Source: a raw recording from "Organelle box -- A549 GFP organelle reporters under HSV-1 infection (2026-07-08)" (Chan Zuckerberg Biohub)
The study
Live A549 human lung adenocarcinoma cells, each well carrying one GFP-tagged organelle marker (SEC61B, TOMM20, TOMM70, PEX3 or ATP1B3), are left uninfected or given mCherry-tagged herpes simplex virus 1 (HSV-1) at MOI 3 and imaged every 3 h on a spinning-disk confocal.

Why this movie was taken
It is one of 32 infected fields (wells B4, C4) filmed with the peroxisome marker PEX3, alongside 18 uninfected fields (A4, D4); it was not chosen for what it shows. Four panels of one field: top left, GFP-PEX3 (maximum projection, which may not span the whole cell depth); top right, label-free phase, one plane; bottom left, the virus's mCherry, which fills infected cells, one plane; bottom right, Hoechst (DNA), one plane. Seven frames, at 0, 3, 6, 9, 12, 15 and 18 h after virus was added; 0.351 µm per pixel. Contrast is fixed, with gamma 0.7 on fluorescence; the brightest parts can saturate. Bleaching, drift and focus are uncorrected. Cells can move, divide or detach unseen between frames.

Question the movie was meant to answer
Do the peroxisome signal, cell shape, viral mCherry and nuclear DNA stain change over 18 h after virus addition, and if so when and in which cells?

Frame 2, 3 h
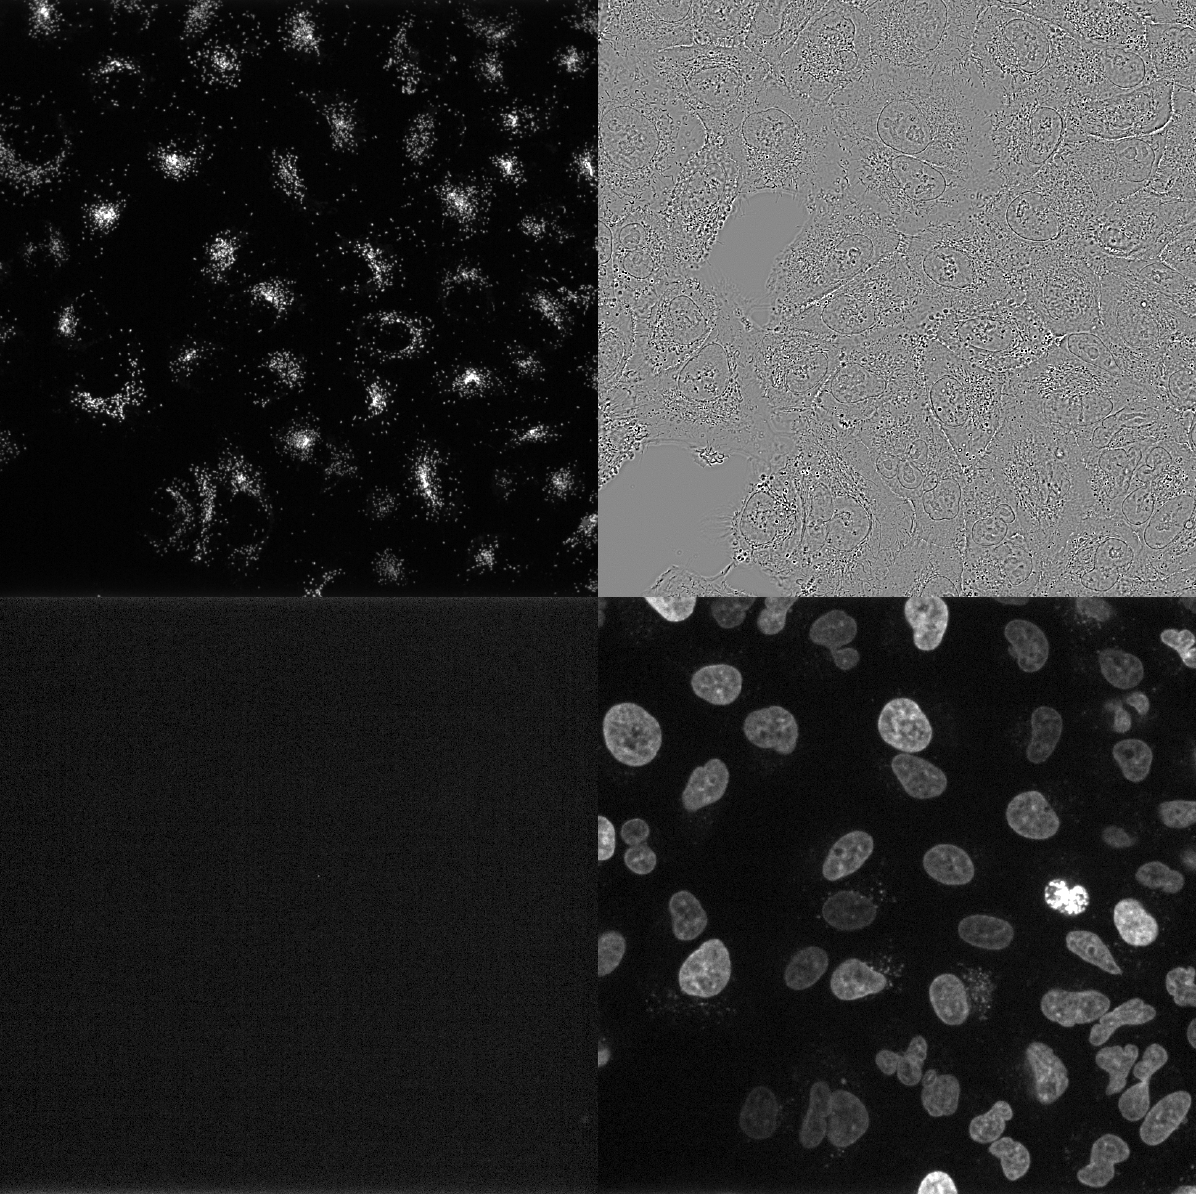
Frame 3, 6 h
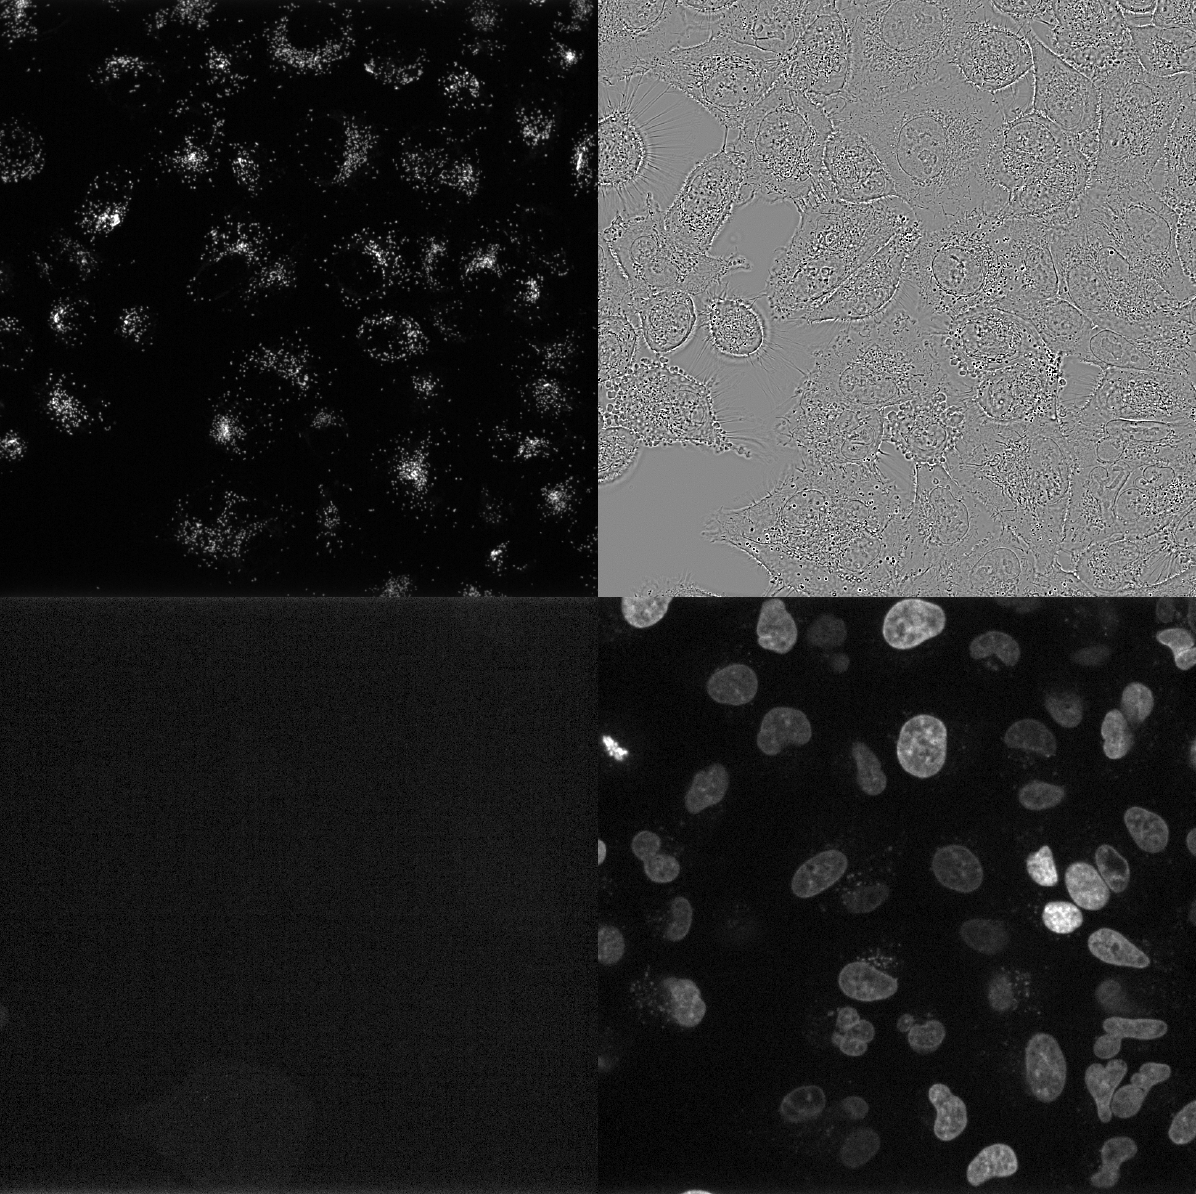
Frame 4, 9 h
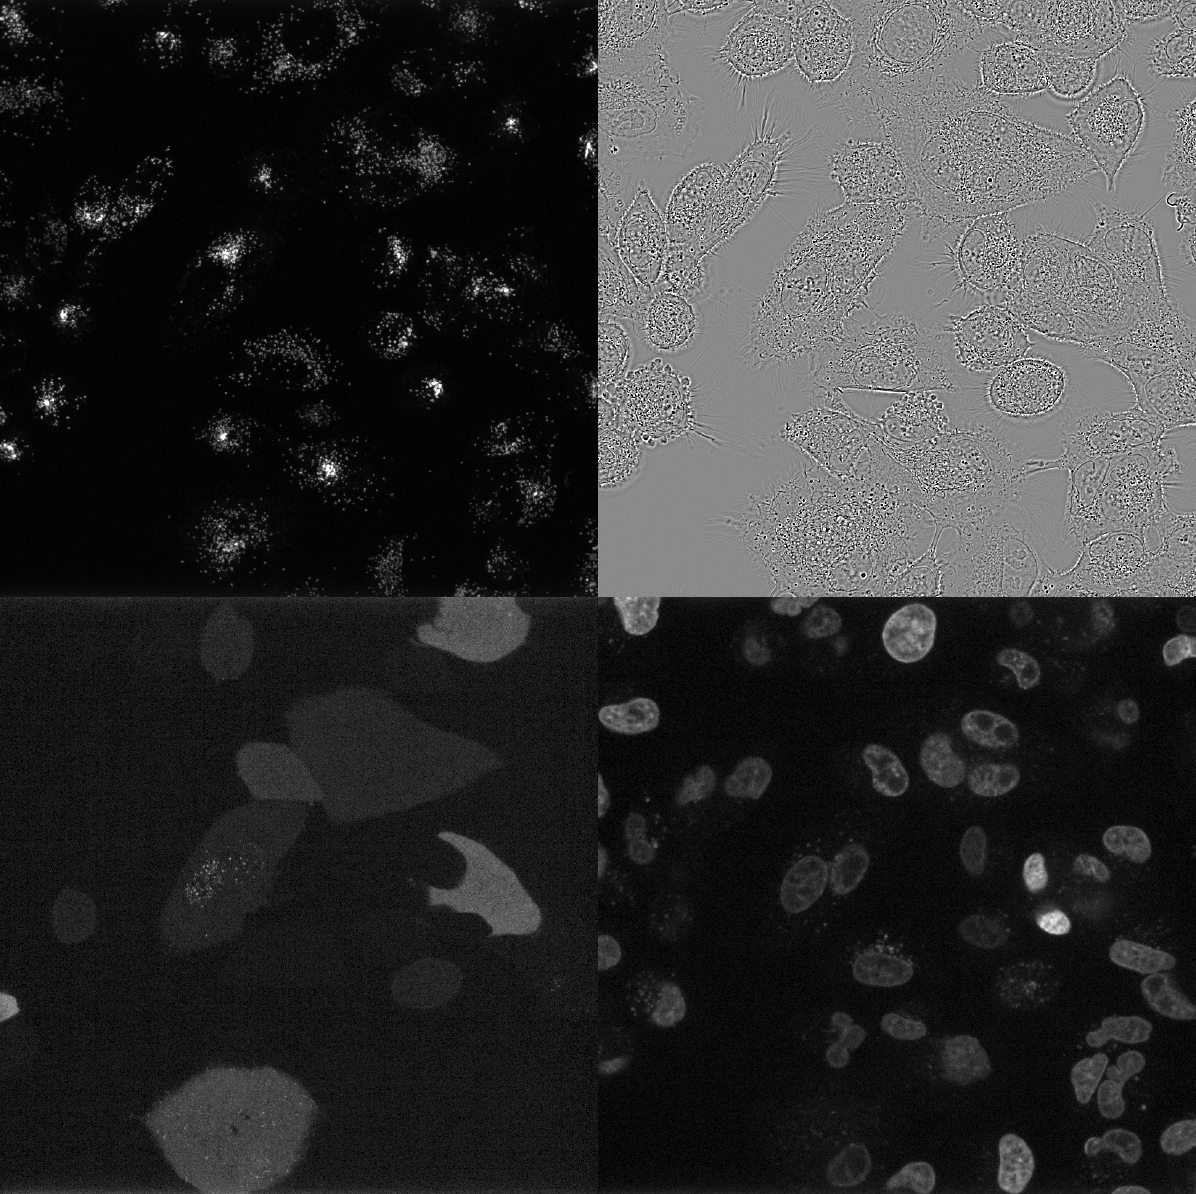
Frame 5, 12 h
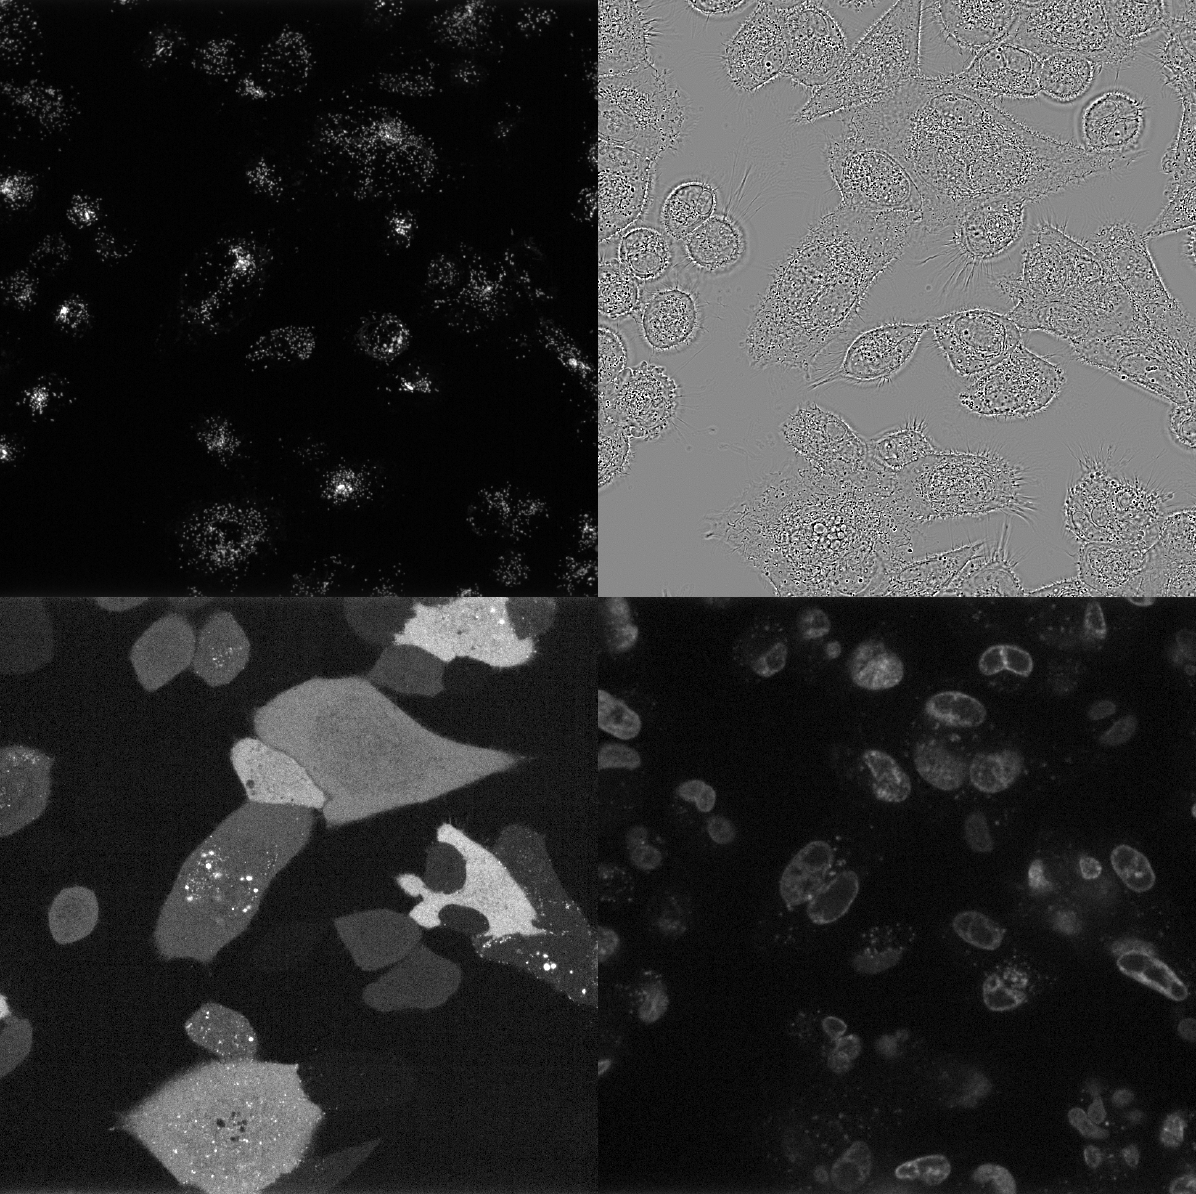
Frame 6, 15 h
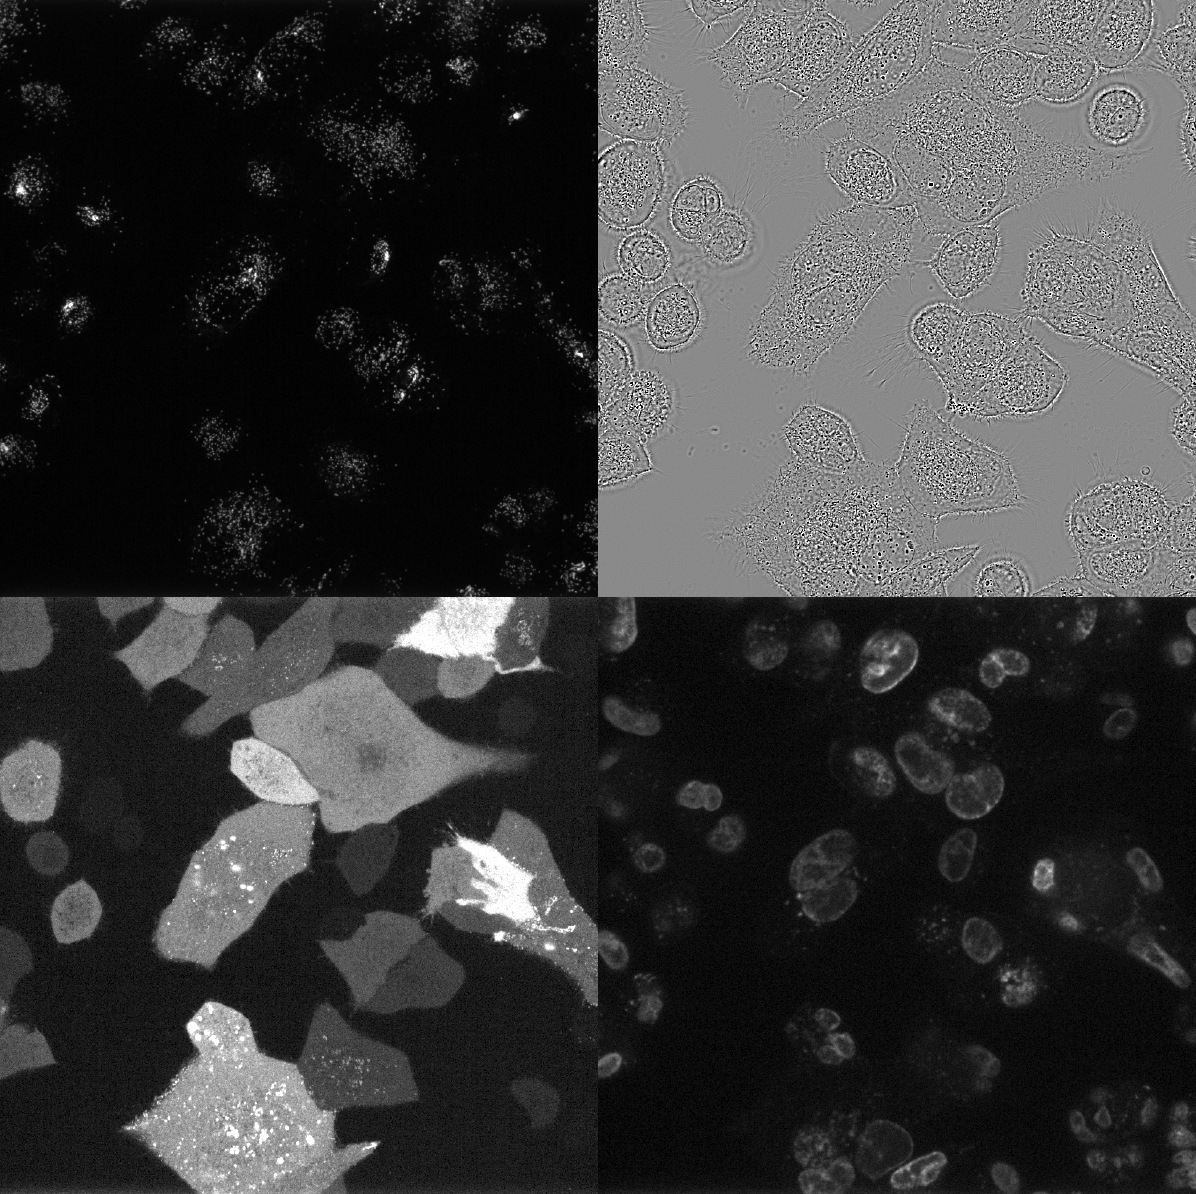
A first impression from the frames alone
Probable early cell fusion near the onset of reporter expression, followed by merging of two peroxisome populations. Seen: at 6 h phase and PEX3 show separate cells there. At 9 h three nuclei and two PEX3 clusters lie in one evenly filled mCherry outline, and by 12 h the clusters have become one field of puncta. Fusion is inferred, since overlap or an unseen rearrangement could occur in the 3 h gap. If real, the timing is notable: mCherry was not visible there at 6 h, so fusion may have used incoming virion glycoproteins (fusion from without) or very early new gB/gD. It would also give a natural assay of how fast peroxisomes intermix compared with cytosol: the cytosolic marker was even by 9 h, the organelles only by 12 h.

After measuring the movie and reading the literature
Herpes-infected lung cells fuse as reporter appears
In one filmed group, and in one similar group in each of two other infected fields, neighbouring lung cells appear to merge into a single multinucleate cell around the time the herpes virus reporter becomes visible, while a claimed delay in the mixing of their peroxisomes is not established.

Herpes simplex virus can make infected cells fuse, though a paper I opened calls this rare in ordinary infection. The first reader proposed it for a kite-shaped cell, perhaps driven by incoming virions, with peroxisomes mixing later than cytosol. No membrane label, fusion block or protein-synthesis block exists here, so cause and membrane continuity are untested.

What is seen, in one group of cells: at 6 h a flat cell with a bright nucleus lies beside a phase-bounded polygon with two nuclei and its own peroxisome cluster. The border between those two is already unclear at 6 h. At 9 h three nuclei lie in one evenly filled mCherry outline, while a contact with another neighbour stays a sharp step to 18 h. Later the mCherry profile has a central dip. Fusion is the best reading, but overlap in one plane and an unseen change in the 3 h gap remain possible.

One similar event appears in each of two of three other infected movies: separate cells or a step at 9 h, one even outline at 12 h. One of these is from the same well as the main movie. I saw none in one other infected field or in two uninfected ones, but uninfected borders are hard to see.

Nuclear dye gives mixed support. The three nuclei went from nearly fivefold different to nearly equal. Across six movies only 2 of 95 unequal neighbour pairs levelled this way, but one was the same bright nucleus against a cell that had not fused, and the test missed the other two events. Dimming to the field level explains it as well as sharing does.

Incoming virions are a poor fit. Neither partner had mCherry at 6 h, with a working control, yet an unknown promoter and maturation delay leave room for viral glycoproteins. Published fusion from without starts within an hour, in a special strain at high dose; the published wild-type window, with drug, is about 4-8 h.

The peroxisome lag is not established. The gap between clusters is 0.59 filled by spot count, or 0.83 by intensity, at 9 h. In uninfected fields about 2 of 623 cluster pairs are so blended, so bridging had begun by then. In B4_4 the two measures disagree. Both partners carry the same GFP, and reporter made after fusion would be even anyway.

Could processing create this? GFP is a maximum projection, so stacked cells could look blended; mCherry and Hoechst are single planes, so focus matters; no averaging is involved in the fusion itself.

Nearest known work is PMC5962101. What is left is a live example of a known process.

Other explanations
1. Fusion from without by input virions: about 5%. Published onset 30-45 min and plain by 3 h, with strain ANG path at MOI 50 on nectin-2 CHO cells (PMC1779275). Here a partner is still separate at 6 h. Lack of mCherry does not show lack of viral protein.
2. Overlap or rearrangement in the 3 h gap: about 9%. Against: even mCherry at 9 h, persistence for 9 h, stepped real contacts. For: single plane, no membrane label.
3. Failed division: about 5%. The left nucleus was large and bright and could have divided unseen; the right pair is followed to 9 h, so this explains at most one nucleus.
4. Hoechst levelling by focus, chromatin change or fading: not excluded, and favoured by the unfused neighbour it also converged with. Bright nuclei in unfused cells also fell, e.g. B4_4 ratio 0.39 for (256,215).
5. Peroxisome blending by nuclear gathering, rounding or dispersal: not separable, since both partners carry the same GFP.

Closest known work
PMC5962101 (opened, passages; nearest): HSV-1 fusion in Vero and BHK21 cells, MOI up to 3. States that fusion is rare in HSV-1 infection; drug-enabled wild-type fusion needs the drug at about 4-8 h. Same: virus, MOI, timing. Differs: drug, endpoint assay, no organelles.
PMC1779275 (opened, passages): fusion from without; differs in strain, dose, cells and timing.
PMC10892784 (opened, passages): ANG gB changes behind syncytia and fusion from without.
PMC13556964 (opened, passages): review of syncytium-forming HSV-1.
PMC5676043 (opened, passages): HSV-1 time-lapse in H1299 lung cells; passages found do not describe fusion.
PMC11166935 (abstract only): organelle tracking to syncytium formation with SARS-CoV-2; other virus.
Left as new: a live A549 example with a peroxisome marker, without mechanism.

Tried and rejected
Faint mCherry at 6 h in either partner: none, with positive control.
Nuclear triplets with starting CV above 0.5: only 4, one being the case; too few. Replaced by pairs: 2 of 95 converged, one of them against an unfused neighbour. None of B4_4's 11 or C4_15's 24 pairs passed this automated test, despite the visible events there, so its sensitivity is poor.
PEX3 valleys above 0.59 between neighbouring clusters 50-100 px apart: about 2 of 623 pair-measurements in the two uninfected movies, up to 21% in some infected frames late. Late infected cells therefore blend more in general, by fusion, rounding or crowding.
Multinucleate frequency, infected versus uninfected: not counted; borders unreliable and A549 nuclei are often lobed.
Bottom pair of the main movie: step at 15 h becomes a slope at 18 h. Fusion in progress or overlap; if fusion, cytosol there is not even, against a rule of fast cytosol mixing.
Integrated Hoechst at 15-18 h merged touching nuclei; not used.

